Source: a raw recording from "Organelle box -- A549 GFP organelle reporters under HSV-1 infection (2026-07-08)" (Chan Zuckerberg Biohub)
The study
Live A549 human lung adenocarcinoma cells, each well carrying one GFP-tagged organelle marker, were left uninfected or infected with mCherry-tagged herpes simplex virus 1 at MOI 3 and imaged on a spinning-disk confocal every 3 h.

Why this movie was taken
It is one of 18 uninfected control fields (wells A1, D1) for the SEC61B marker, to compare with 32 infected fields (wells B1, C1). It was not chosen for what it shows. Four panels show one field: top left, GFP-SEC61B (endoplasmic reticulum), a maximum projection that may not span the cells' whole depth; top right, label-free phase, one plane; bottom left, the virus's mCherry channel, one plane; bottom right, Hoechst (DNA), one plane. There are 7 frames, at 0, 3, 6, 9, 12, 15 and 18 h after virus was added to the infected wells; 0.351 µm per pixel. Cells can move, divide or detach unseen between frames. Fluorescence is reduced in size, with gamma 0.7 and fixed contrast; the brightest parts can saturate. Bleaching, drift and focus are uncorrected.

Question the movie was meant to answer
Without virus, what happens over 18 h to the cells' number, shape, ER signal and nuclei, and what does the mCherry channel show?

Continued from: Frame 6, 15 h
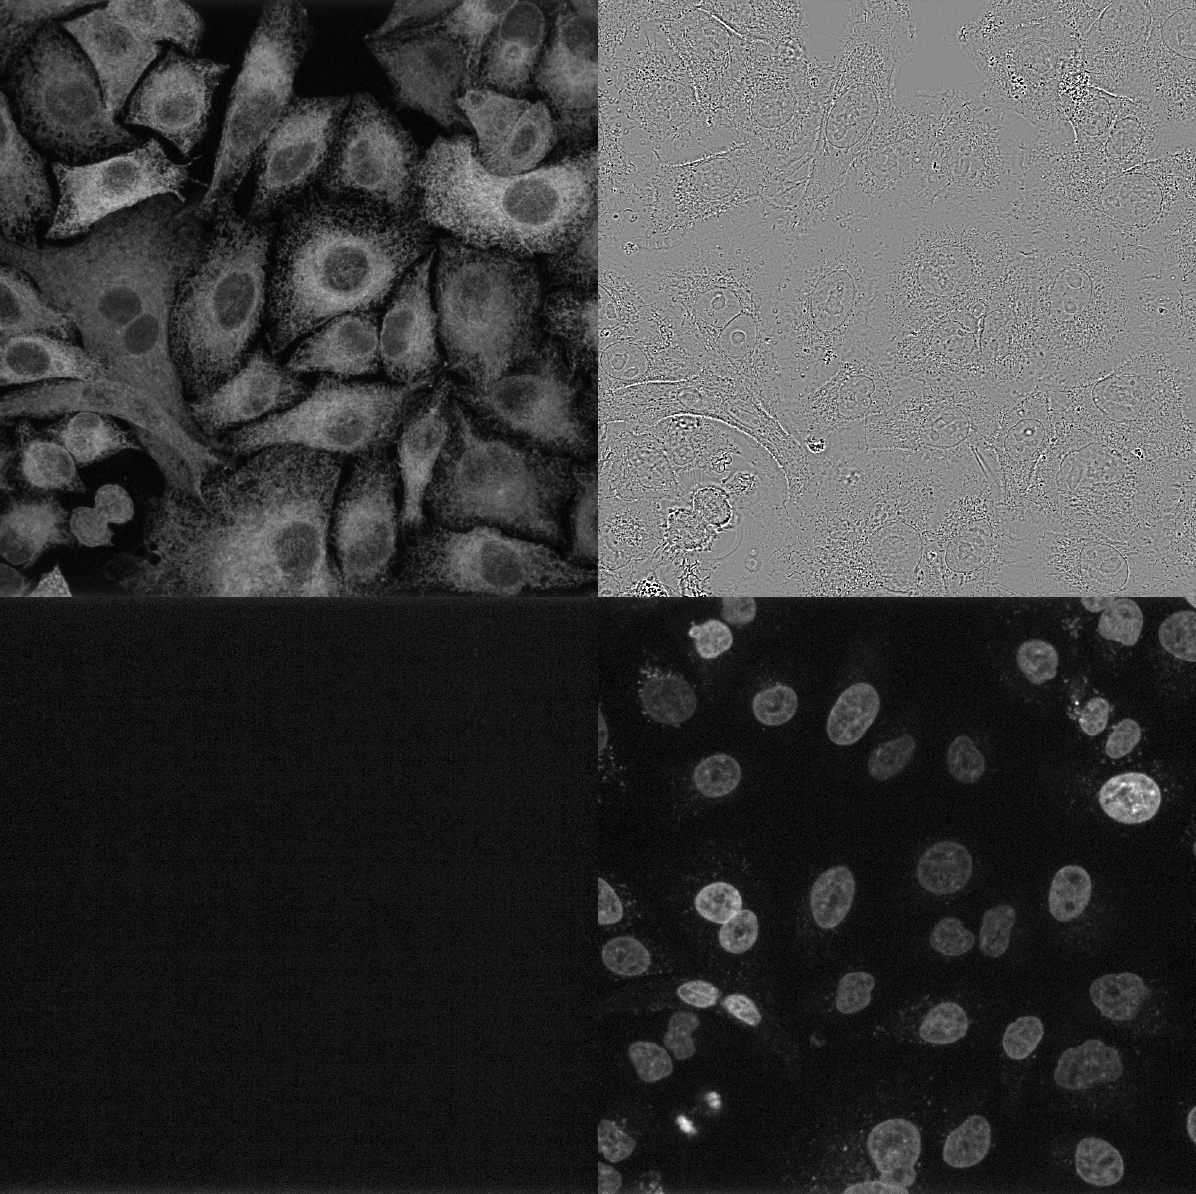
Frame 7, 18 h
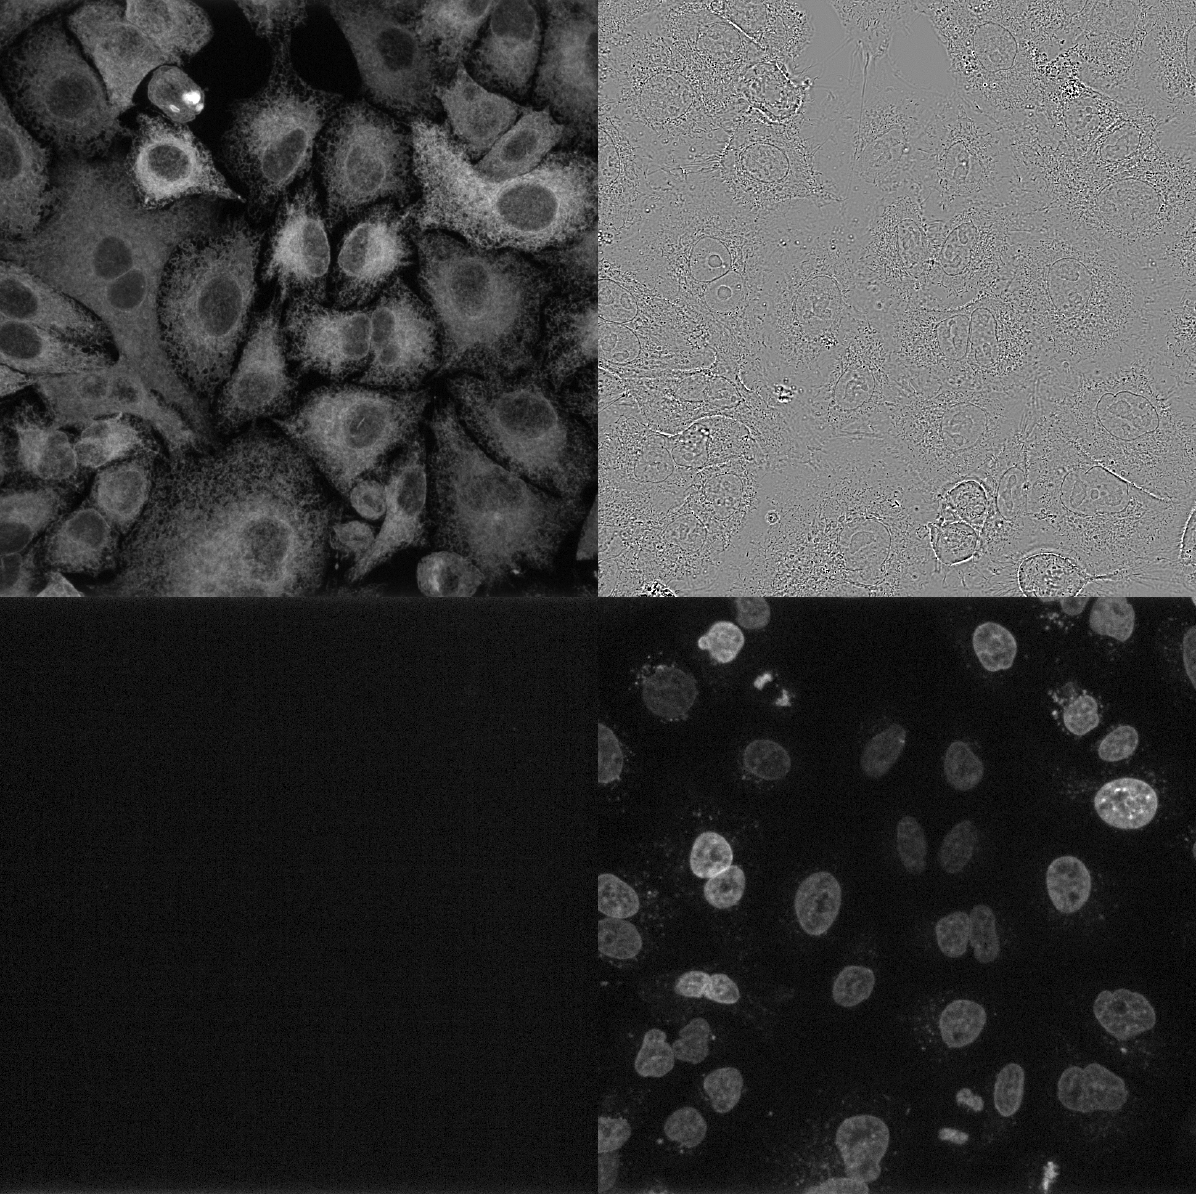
The uninfected culture is still dividing at 18 h, catching cells at successive mitotic stages. At the lower edge, one cell has rounded up with its chromosomes in an edge-on metaphase plate that excludes SEC61B. The cell beside the large lower cell has reached telophase: two compact chromatin bars lie in two small ER-filled lobes. The lower-left telophase cell has become two respread daughters with decondensed nuclei, helping fill that gap. In the central island, the cell with the large, round nucleus has been replaced by mirror-image daughters, their ER massed on the sides away from each other.

A rounded cell at upper left was flat with an ordinary nucleus at 15 h. Its two Hoechst clumps, about 10 µm apart, and the fine fibres beside it fit anaphase. Its patchy, very bright SEC61B does not by itself mean apoptosis, because a metaphase cell in another uninfected field concentrates SEC61B in bright patches too; the clumps are irregular, though, so abnormal division or death remains possible.

The arched cell's concave edge has relaxed and its nuclei have rounded and touch, supporting one binucleate cell whose tension has eased. The upward-moving spindle has probably left the field, leaving phase-visible fibres. ER meshes otherwise persist, and mCherry remains at background.

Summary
Uninfected A549 cells keep crawling, spreading and dividing while their ER is continually reshaped to fit. At 0 h, loose islands of mostly interphase cells carry a SEC61B network dense around the nucleus and lacy at the edge, and two small left-edge cells are still joined by a thin bridge. From 0 to 6 h, migration dominates: a spindle cell retracts its tail, broadens, then narrows again, a large cell advances behind a ruffled front, and a flat binucleate cell moves away from the island. Proliferation becomes visible by 9 h, when one cell is in late anaphase or telophase with ER in both lobes. New daughter pairs appear at 12 and 15 h, and another cell is in telophase at 15 h. At 18 h, one cell is in metaphase, another in telophase, and a third rounded cell is probably in anaphase. Mitotic cells round up, and their daughters flatten and rebuild an interphase ER mesh. Division plus spreading and migration fills most of the gaps. The first binucleate cell keeps both nuclei throughout and does not visibly divide.

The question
Cell number rises: visible nuclei increase from roughly 29 to about 44, counted by eye, though cells also cross the field edge. ER-labelled area grows from about 44% to 89% of the field. Most cells stay spread, change shape as they migrate and become more crowded; rounding is mainly mitotic. ER meshes persist without general collapse. Mean displayed SEC61B grey level within cells falls slightly, by about 9%, as it does in other uninfected fields; uncorrected fluorescence prevents a firm statement about SEC61B amount. Nuclei remain mostly oval and textured, apart from mitotic and a few deformed ones. No death is certain; one rounded cell at 18 h is probably dividing but could be dying. The mCherry channel stays at background in every frame, whereas an infected field with the same display shows clear signal by 12 h. The movie answers clearly for shape, ER organisation and mCherry (0 versus 18 h), but only partly for death, exact division rate and ER intensity.

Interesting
1. Two small left-edge cells are joined at 0 h by a thin ER-containing bridge with faint Hoechst across it. At 9 h, what is probably the same pair has a Hoechst strand linking two tapered nuclei through a narrow neck; by 15 h both nuclei share one arched ER territory, and at 18 h they touch. An unresolved chromatin bridge followed by cleavage-furrow regression would explain this (moderate confidence; tracking between 0 and 6 h is uncertain), an outcome known from other cells (PMC8699595). Overlapping but separate cells under tension are the alternative. Faster imaging with lamin, membrane and midbody markers would separate them.

2. Two small central-island neighbours, probably sisters, have separated nuclei at 15 h but closely apposed nuclei at 18 h, with little visible ER boundary between them. Cytokinesis may have regressed, which would generate a binucleate cell, or nuclei may simply have moved to the contact (low confidence). A membrane marker and three-dimensional imaging would test this.

3. Hoechst puncta persist outside several nuclei; at upper right they lie mainly beside one daughter after division. They could be lysosomal dye, micronuclei, mitochondrial DNA or mycoplasma (puncta certain, identity unknown). Lysosome and mitochondrial markers, lamin staining and mycoplasma PCR would distinguish these.

